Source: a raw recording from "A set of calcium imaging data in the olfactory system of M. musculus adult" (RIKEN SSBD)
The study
In vivo two-photon GCaMP imaging of sensory neuron cell bodies, their axon terminals in glomeruli, and mitral/tufted (M/T) cells. The collection compares activity during nasal airflow and during odors at several dilutions. Most recordings are narrow, fast-scanned strips meant to follow single sniff cycles.

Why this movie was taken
It is one odor trial of many, in a living, tracheotomized mouse under artificial sniffing (one cycle per 0.6 s, inferred). GCaMP3 (brighter when calcium rises) is in M/T cells; that these are dendrites in glomeruli is inferred. Odor: benzaldehyde 1:100 (inferred from the file label), for 12 s. Stimulus times are not recorded; onset at about 55 s is inferred from sampled trials, so offset would be about 67 s. Both panels show the same 175 x 24 µm strip, 0.66 µm per pixel. Top: fluorescence, fixed contrast, lightly smoothed. Bottom: dF/F against the 48-53 s mean, blurred 4 µm: black no change; red +30%, yellow +80%, white +150% or more; blue -25%, cyan -50%. 248 frames, 0.113 s apart, each the mean of 4 scans, covering 48.0-75.8 s of an 81 s recording. No motion or bleaching correction.

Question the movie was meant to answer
Does M/T cell fluorescence change around the odor exposure or with the sniff cycle, and if so where, when and in which direction?

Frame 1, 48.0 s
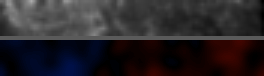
Mitral and tufted (M/T) cells are the output neurons of the olfactory bulb. Each sends an apical dendrite into a glomerulus, where axons of sensory neurons sharing one receptor release glutamate onto its tuft, while periglomerular and other local interneurons restrain both sides of the synapse. From other work, airflow alone can drive some sensory neurons, so artificial sniffing can pace M/T cells without odor. Benzaldehyde could add excitation in glomeruli whose receptors bind it, or lower calcium in others through lateral inhibition. GCaMP3 reports this calcium, but its decay over hundreds of milliseconds would blunt a 0.6 s rhythm.

The M/T processes are now in their pre-odor state, about 7 s before the inferred onset. A strongly labelled, mottled neuropil about 70 µm across, with curved strands at its border, adjoins a dimmer one; these are probably the tufts of two neighbouring glomeruli, though brightness may reflect indicator expression or focal depth as much as resting calcium. The brighter territory sits slightly below its baseline mean and parts of the dimmer one slightly above, all within roughly 20%. That fits ongoing airflow-driven or spontaneous fluctuation, but noise or slight tissue movement could also produce it, and one frame cannot reveal a sniff rhythm.

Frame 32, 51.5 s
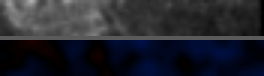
The M/T dendrites remain in their pre-odor state, but they are not quiet: both territories already pulse about once per 0.6 s, by roughly 5% either side of baseline. The brighter tuft crests about 0.2 s after the dimmer one, so one is often above its mean while the other is below; the opposition at 48.0 s was one phase of this cycle, not a lasting difference. Neither tuft shows a sustained calcium change.

The period matches the inferred artificial sniff, so airflow probably paces both glomeruli before any odor. In other work most tufted cells and some mitral cells lock to sniffing without odor, and their preferred phases diverge (PMC7378796). Different sensory neurons, a different mix of mitral and tufted dendrites, or local inhibition could each set the lag. Each territory shifts nearly uniformly and the border strands keep their place with almost no sideways motion at this rhythm, which argues against tissue movement as the main cause, though axial motion is harder to exclude. Photon noise adds finer patchiness.

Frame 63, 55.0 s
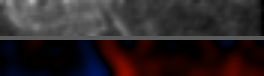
A thin M/T process between the two tufts, probably a dendrite skirting the glomerular border, has just brightened by roughly 30% over baseline, well outside the range of a few percent up to about 12% it showed during the preceding seconds. The rise is confined to this process. It coincides with the inferred odor onset, so it may be the start of an odor response in one early neuron.

The neuropil around it is still doing what it did before. Both tufts have kept pulsing about every 0.6 s, and the dimmer one is now at the crest expected from that rhythm, only about 3% above baseline. The brighter tuft is near its mean, and its edge beside the process is about 6% low, as it has been at other moments. The alternation between the tufts is therefore the ordinary airflow-paced cycle, and by itself shows neither odor excitation nor lateral inhibition. A small focal shift could also sharpen so thin a process; a calcium response should grow over the next fractions of a second.

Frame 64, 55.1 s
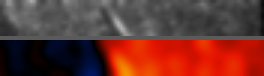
The M/T dendrites of the dimmer glomerulus have just been excited together. Within 0.113 s their calcium signal jumped from near baseline to roughly 25-45% above it across the whole visible territory, with the border process reaching about 60%. The rise stops at the edge of the brighter tuft, which stays around or slightly below baseline. This respects glomerular identity: the tufts in one glomerulus share sensory input from one receptor type and, from other work, are synchronized by gap junctions and glutamate spillover. The border process probably belongs to the responding glomerulus.

The timing fits the first odor-bearing inhalation, although a spontaneous or airflow-driven burst remains possible until the rise lasts or repeats. It is already several times larger than any pre-odor pulse. A focal shift would hardly lift a whole territory this evenly, and the border process, which rose one frame earlier at 55.0 s, probably led this response. The brighter tuft's slight dip is no deeper than before odor, so it does not show lateral inhibition.

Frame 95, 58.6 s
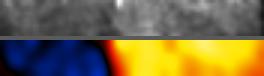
The M/T dendrites of the responding glomerulus are now driven sniff by sniff on top of sustained excitation. The first pulse reached about 95-100% above baseline by 55.3-55.4 s and the second about 125% at 55.9 s. Pulses have recurred every 0.6 s since, at the same sniff phase as before odor, their crests easing to about 110% and their troughs staying near 80-90%. This fits glutamate release renewed by each odor-laden inhalation, with GCaMP3's slow decay filling the gaps only partly. The decline of the crests suggests adaptation has begun.

The border process behaves differently: it rose smoothly to a peak near 56.0 s, fell to half by about 57.6 s and to roughly a quarter by 58.6 s, while a bright process beside it persisted. Its neuron probably adapted or was inhibited, though it is too thin to exclude a small focal shift.

The neighbouring tuft has sunk gradually to about 10% below baseline, up to 15% beside the responder. It has also lost its own later-phase rhythm; a weak ripple in step with the responder remains, some of which may be scattered light. Lateral inhibition of airflow-driven activity fits both changes, but a focal shift is not excluded, since the tuft's bright strands dimmed and blurred as the responder rose.

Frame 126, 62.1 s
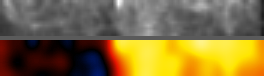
The M/T dendrites of the responding glomerulus are still strongly excited about 7 s after the inferred onset, but they are adapting. They pulse every 0.6 s, and the pulse crests have eased from about 110% to 95-105% above baseline and the troughs from about 80% to 70%. The cycle average has lost about a fifth since its early peak. Each inhalation therefore still delivers glutamate, probably less of it. In other work, habituation of mouse glomeruli to a longer odor exposure arose mainly in the sensory neurons (PMC4585128).

The neighbouring tuft has largely lost its dip. Its average climbed from about 10% below baseline to around baseline, leaving mainly the part nearest the responder low. This reversal argues against bleaching as the cause of the earlier decline. Lateral inhibition should weaken if the responder's output adapts or the interneurons tire, so the recovery does not rule it out; growing input to this tuft or a focal shift could contribute. The neighbour now also ripples by a few percent in step with the responder, which may be odor-phase input or light scattered from that glomerulus. The residual border dip could be local inhibition, but is too weak to establish it.

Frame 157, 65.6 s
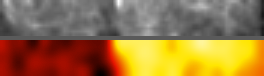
The M/T dendrites of the neighbouring tuft have moved from around baseline to weakly raised calcium, roughly 10-20% above it across most of the territory. The average rose steadily; the ups and downs riding on it, such as the crests at 63.8 and 64.3 s, are pulses every 0.6 s in step with the responder. The rise is weakest beside the responding glomerulus, where the residual dip has given way to a slight increase, so light spilling from that glomerulus is an unlikely cause.

The responder continues to pulse, with crests near 90% and troughs near 60-65% above baseline. Its decline has slowed and its average is nearly level about 10 s after the inferred onset, so adaptation seems to be reaching a steady state rather than ending the response. Because the responder is no longer changing while the neighbour's average climbs, the two trends have parted: weak benzaldehyde input to the neighbour, fading inhibition, or a slow focal shift remain possible. Pulsing in step suggests that odor-bearing inhalations reach both, with scattered light adding a little. Net inhibition of the neighbour is no longer visible.

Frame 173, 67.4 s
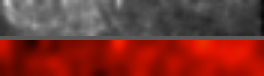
The M/T dendrites of the responding glomerulus have lost their odor drive, close to the inferred offset. They gave three more pulses, averaging about 90% above baseline at 65.6, 66.1 and 66.7 s and falling to about 60-65% between. After the last, the signal fell to about 57% by 67.0 s and 24% by 67.4 s, when another pulse was due. It halves roughly every 0.3 s, which suggests glutamate input stopped and calcium is being cleared, with little sustained firing.

The neighbouring tuft pulsed at the same moments, and its crests grew from about 16% to nearly 30% at 66.7 s, so its drive was still increasing at the end of the odor. It then fell to about 10% at 67.3 s as the responder collapsed and has begun to rise again, to about 17%. The shared fall fits loss of a common odor-phase input, with some scattered light contributing. Because its signal turned upward while the responder kept falling, the remaining rise is not merely spilled light.

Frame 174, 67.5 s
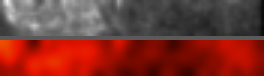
The M/T dendrites of the neighbouring tuft have just been excited together while those of the responding glomerulus keep quieting. Within 0.113 s the neighbour's calcium signal jumped from about 10-20% to roughly 25-35% above baseline across most of its territory, its largest single step so far. The responder meanwhile fell from 20-30% to about 10-25%, so the jump cannot be light spilling from it.

The neighbour has also changed its timing. During odor it pulsed in step with the responder, and the next shared pulse was due near 67.3 s; it was then at its lowest, and is rising only now, at the later sniff phase it held before odor. That fits the end of odor-phase input or inhibition and the return of the neighbour's own airflow-paced drive, now far stronger than its pre-odor pulses of about 5%. Release from lateral inhibition or a separate offset response could amplify it. Release alone should not carry the tuft above its pre-odor pulses, so later sniffs must show how large and lasting this is.

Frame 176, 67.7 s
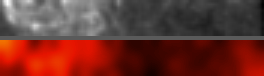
The M/T dendrites of the neighbouring tuft have passed the crest of their first post-odor pulse, while those of the responding glomerulus have nearly finished recovering. The neighbour's calcium climbed one step further at 67.6 s, to roughly 30-40% above baseline across most of the tuft, then eased to about 20-35% by 67.7 s. A rise over about 0.2-0.3 s followed by a quick fall has the shape of a single sniff-paced pulse. Its crest came about 0.9 s after the last shared pulse, which does not continue the odor-phase rhythm but falls where the tuft's pre-odor rhythm predicts. Ordinary airflow timing with enhanced gain therefore explains the delay better than a slow offset response, though a rebound could provide the gain.

The responder kept falling without a pulse, to about 5-15% over most of its territory, with its far edge lingering near 15-20%. Its smooth decline fits calcium clearance and GCaMP3 decay after glutamate input ceased. Both tufts dimmed together in the last step, which weakens an opposing focal shift as the cause.

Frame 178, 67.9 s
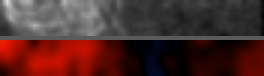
The M/T dendrites of the responding glomerulus have now essentially returned to their pre-odor calcium level, about 1.2 s after their last odor-driven pulse. Most of the tuft is within about 5% of baseline; the part nearest the neighbour is marginally below, too little to call an inhibitory undershoot. Its far edge still holds about 10%, perhaps because dendrites there were driven later or clear calcium more slowly. The decline has been smooth and pulse-free. Before odor this glomerulus followed each sniff weakly, so either that airflow drive has been lost for now or it is hidden under the decay.

The neighbouring tuft fell to about 20% by 67.8 s and has leveled there while the responder kept dropping. This is the trough expected between two of its pulses, and it is well above the troughs of its pre-odor rhythm, which lay slightly below baseline. Its calcium therefore rests on a raised level, from slow GCaMP3 decay, continuing input or partial release from inhibition; the next pulse should come within about 0.2 s if airflow paces it.

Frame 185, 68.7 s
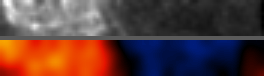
The M/T dendrites of the neighbouring tuft are now pulsing with each expected sniff, while those of the responding glomerulus sink below their pre-odor level. The neighbour's calcium signal crested near 42% above baseline at 68.2 s, eased to roughly 28% at 68.5 s, and is back near 43%. With the 67.6 s crest, these pulses recur about every 0.6 s, at the sniff phase the tuft held before odor but about twice as large and on a raised level. Airflow input amplified by an offset rebound, residual odor or release from lateral inhibition would fit.

The responder instead declined without a pulse to about 5-10% below baseline across most of its territory; only its far edge stays slightly positive. It has lost the weak sniff rhythm it showed before odor, so this looks like withdrawal of its airflow-driven activity: fatigued sensory neurons, M/T afterhyperpolarization, or lateral inhibition, possibly driven by the neighbour. A slow focal drift could add to the lower level, but cannot readily explain pulses confined to one tuft.

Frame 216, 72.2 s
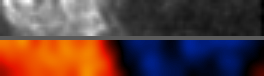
The M/T dendrites of the neighbouring tuft are holding their post-odor excitation, still pulsing every 0.6 s, while those of the responding glomerulus stay below their pre-odor level. The neighbour's crests strengthened from about 45% to 50-55% above baseline by 70.5 s and have stayed there, with troughs near 35%. The part beside the responder is now as active as the rest, so the excitation involves the whole visible tuft.

Release from odor-evoked inhibition alone should restore the pre-odor level, not exceed it for five seconds, so an added drive is needed: rebound, a delayed offset response or lingering odor. In other work some juxtaglomerular interneurons respond specifically at odor offset (PMC3578271), so local circuits are one possible source. The responder's steady deficit of about 8% comes with no detectable sniff rhythm, which fits reduced airflow drive through sensory fatigue, or inhibition by the active neighbour; weaker responder output could in turn disinhibit the neighbour. Slow axial drift may contribute to this lasting opposition, although the strands largely keep their places.

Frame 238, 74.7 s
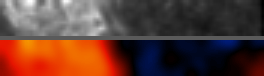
The M/T dendrites of the responding glomerulus are slowly recovering from their post-odor undershoot, while those of the neighbouring tuft remain excited nearly 8 s after the inferred offset but have begun to wane. The responder's deficit shrank from about 8% to about 2-3%, mostly after 73.0 s, with only patches still low. Its sniff rhythm has not returned.

The neighbour still pulses every 0.6 s, but its crests fell from about 54% to 44% above baseline and its troughs from about 37% to 27-32%. The recovery and the waning therefore overlap, as expected if the neighbour's output had been inhibiting the responder and is now easing. The neighbour remains far above baseline, however, so fatigue wearing off in the sensory neurons or M/T cells is equally compatible. The strands of the neighbour also shifted back by roughly 1 µm around 73 s, and the border process has become more distinct without the responder being excited, so a small tissue or focal shift probably contributes to the apparent recovery.

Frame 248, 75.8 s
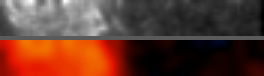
The M/T dendrites of the neighbouring tuft are still being driven sniff by sniff almost 9 s after the inferred offset, and those of the responding glomerulus have returned to their pre-odor calcium level. The neighbour's signal crested near 42-44% above baseline at 74.7, 75.4 and 75.8 s and fell to about 28-32% at 75.0 and 75.6 s, so its pulses keep their 0.6 s spacing while the raised level beneath them stays somewhat lower than at its height around 71-72 s. Airflow probably paces them, while the cause of the raised level (rebound, delayed offset drive or lingering odor) stays unresolved.

The responder's last low patches filled in to within about 5% of baseline, but the weak sniff rhythm it had before odor is still absent. Its recovery is therefore in level only, and airflow drive to it may remain fatigued or suppressed; in other work odor habituation of mouse glomeruli outlasted a longer exposure by minutes (PMC4585128). The lack of pulses here makes shared rhythmic motion an unlikely source of the neighbour's. Slow focal drift could explain part of the return to baseline.

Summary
Mitral/tufted (M/T) dendrites in two adjoining territories, probably neighbouring glomeruli, received separate inputs and answered the same odor trial differently. Before odor (48.0-54.9 s) both pulsed by about 5% every 0.6 s, the brighter tuft about 0.2 s after the dimmer one. At 55.0-55.1 s, near the inferred onset, a border process and then the whole dimmer glomerulus were excited, reaching about 125% above baseline at the second pulse (55.9 s). It pulsed with every sniff throughout the odor and adapted: crests fell to about 90% and its average by about a quarter before leveling near 64 s. After 66.7 s its calcium collapsed, reached baseline by 67.9 s, undershot by 5-10% without any sniff rhythm, and regained its level, but not its rhythm, by 75.8 s.

The neighbouring tuft lost its own rhythm and dipped about 10% early in the odor (58.6 s), drifted up to about 20-30% by 66.7 s while pulsing in step with the responder, then returned to its pre-odor sniff phase with larger pulses. Their crests reached 50-55% above baseline (70.5-72.3 s) and waned to about 42-44% by 75.8 s. Lateral inhibition could explain the dip and lost rhythm, but this movie does not establish it.

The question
Yes, for both odor and sniff rhythm, although stimulus and sniff times are inferred. M/T fluorescence rose throughout the visible responding glomerulus from 55.1 s, stayed high with gradual adaptation and fell by 67.4 s. The neighbour first decreased weakly, then increased, mainly after 67.4 s. The responder's late undershoot is a smaller decrease.

A 0.6 s rhythm ran through both tufts before odor, through the responder for the whole odor period, and through the neighbour until the end; only the responder after odor lacked it. Three other benzaldehyde trials of this field repeat the pre-odor lag, the adapting response, the early dip (about 5-14%), the undershoot and the neighbour's pulsed post-odor excitation, so these are tied to the trial rather than chance. The neighbour's rise before offset was largest here. No blank-air trial was available, and a repeatable lateral shift of about 1 µm accompanies the odor, so benzaldehyde causation and inhibition remain unproven and the weak decreases could include a focal component.

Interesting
1. The neighbour's excitation outlasted the inferred offset by almost 9 s while the responder fell silent. It could be rebound, delayed offset drive or lingering odor. I am confident of the rise, which recurs across trials, but not of its cause. Blank air, varied odor durations and a measured odor trace, plus imaging of sensory terminals, would separate these.

2. The responder's level recovered by 75.8 s but its airflow rhythm did not. Lasting sensory or M/T fatigue fits, as does inhibition from the neighbour; confidence is moderate at best, because a slow tissue shift overlapped the recovery. A calcium-insensitive second fluorophore would test drift; a test odor pulse during the undershoot, with terminal imaging, would test fatigue.

3. The neighbour switched sniff phase: late before odor, in step with the responder during it, late again within one cycle of offset. Odor may replace this tuft's airflow timing with odor-driven timing, or inhibition may remove it and leave a shared signal. I am confident of the switch, less so that the in-step ripple is all its own, since some may be scattered light. Recording airflow, changing its rate and briefly stopping it would test the pacing; labelling single dendrites sparsely would test the scatter.

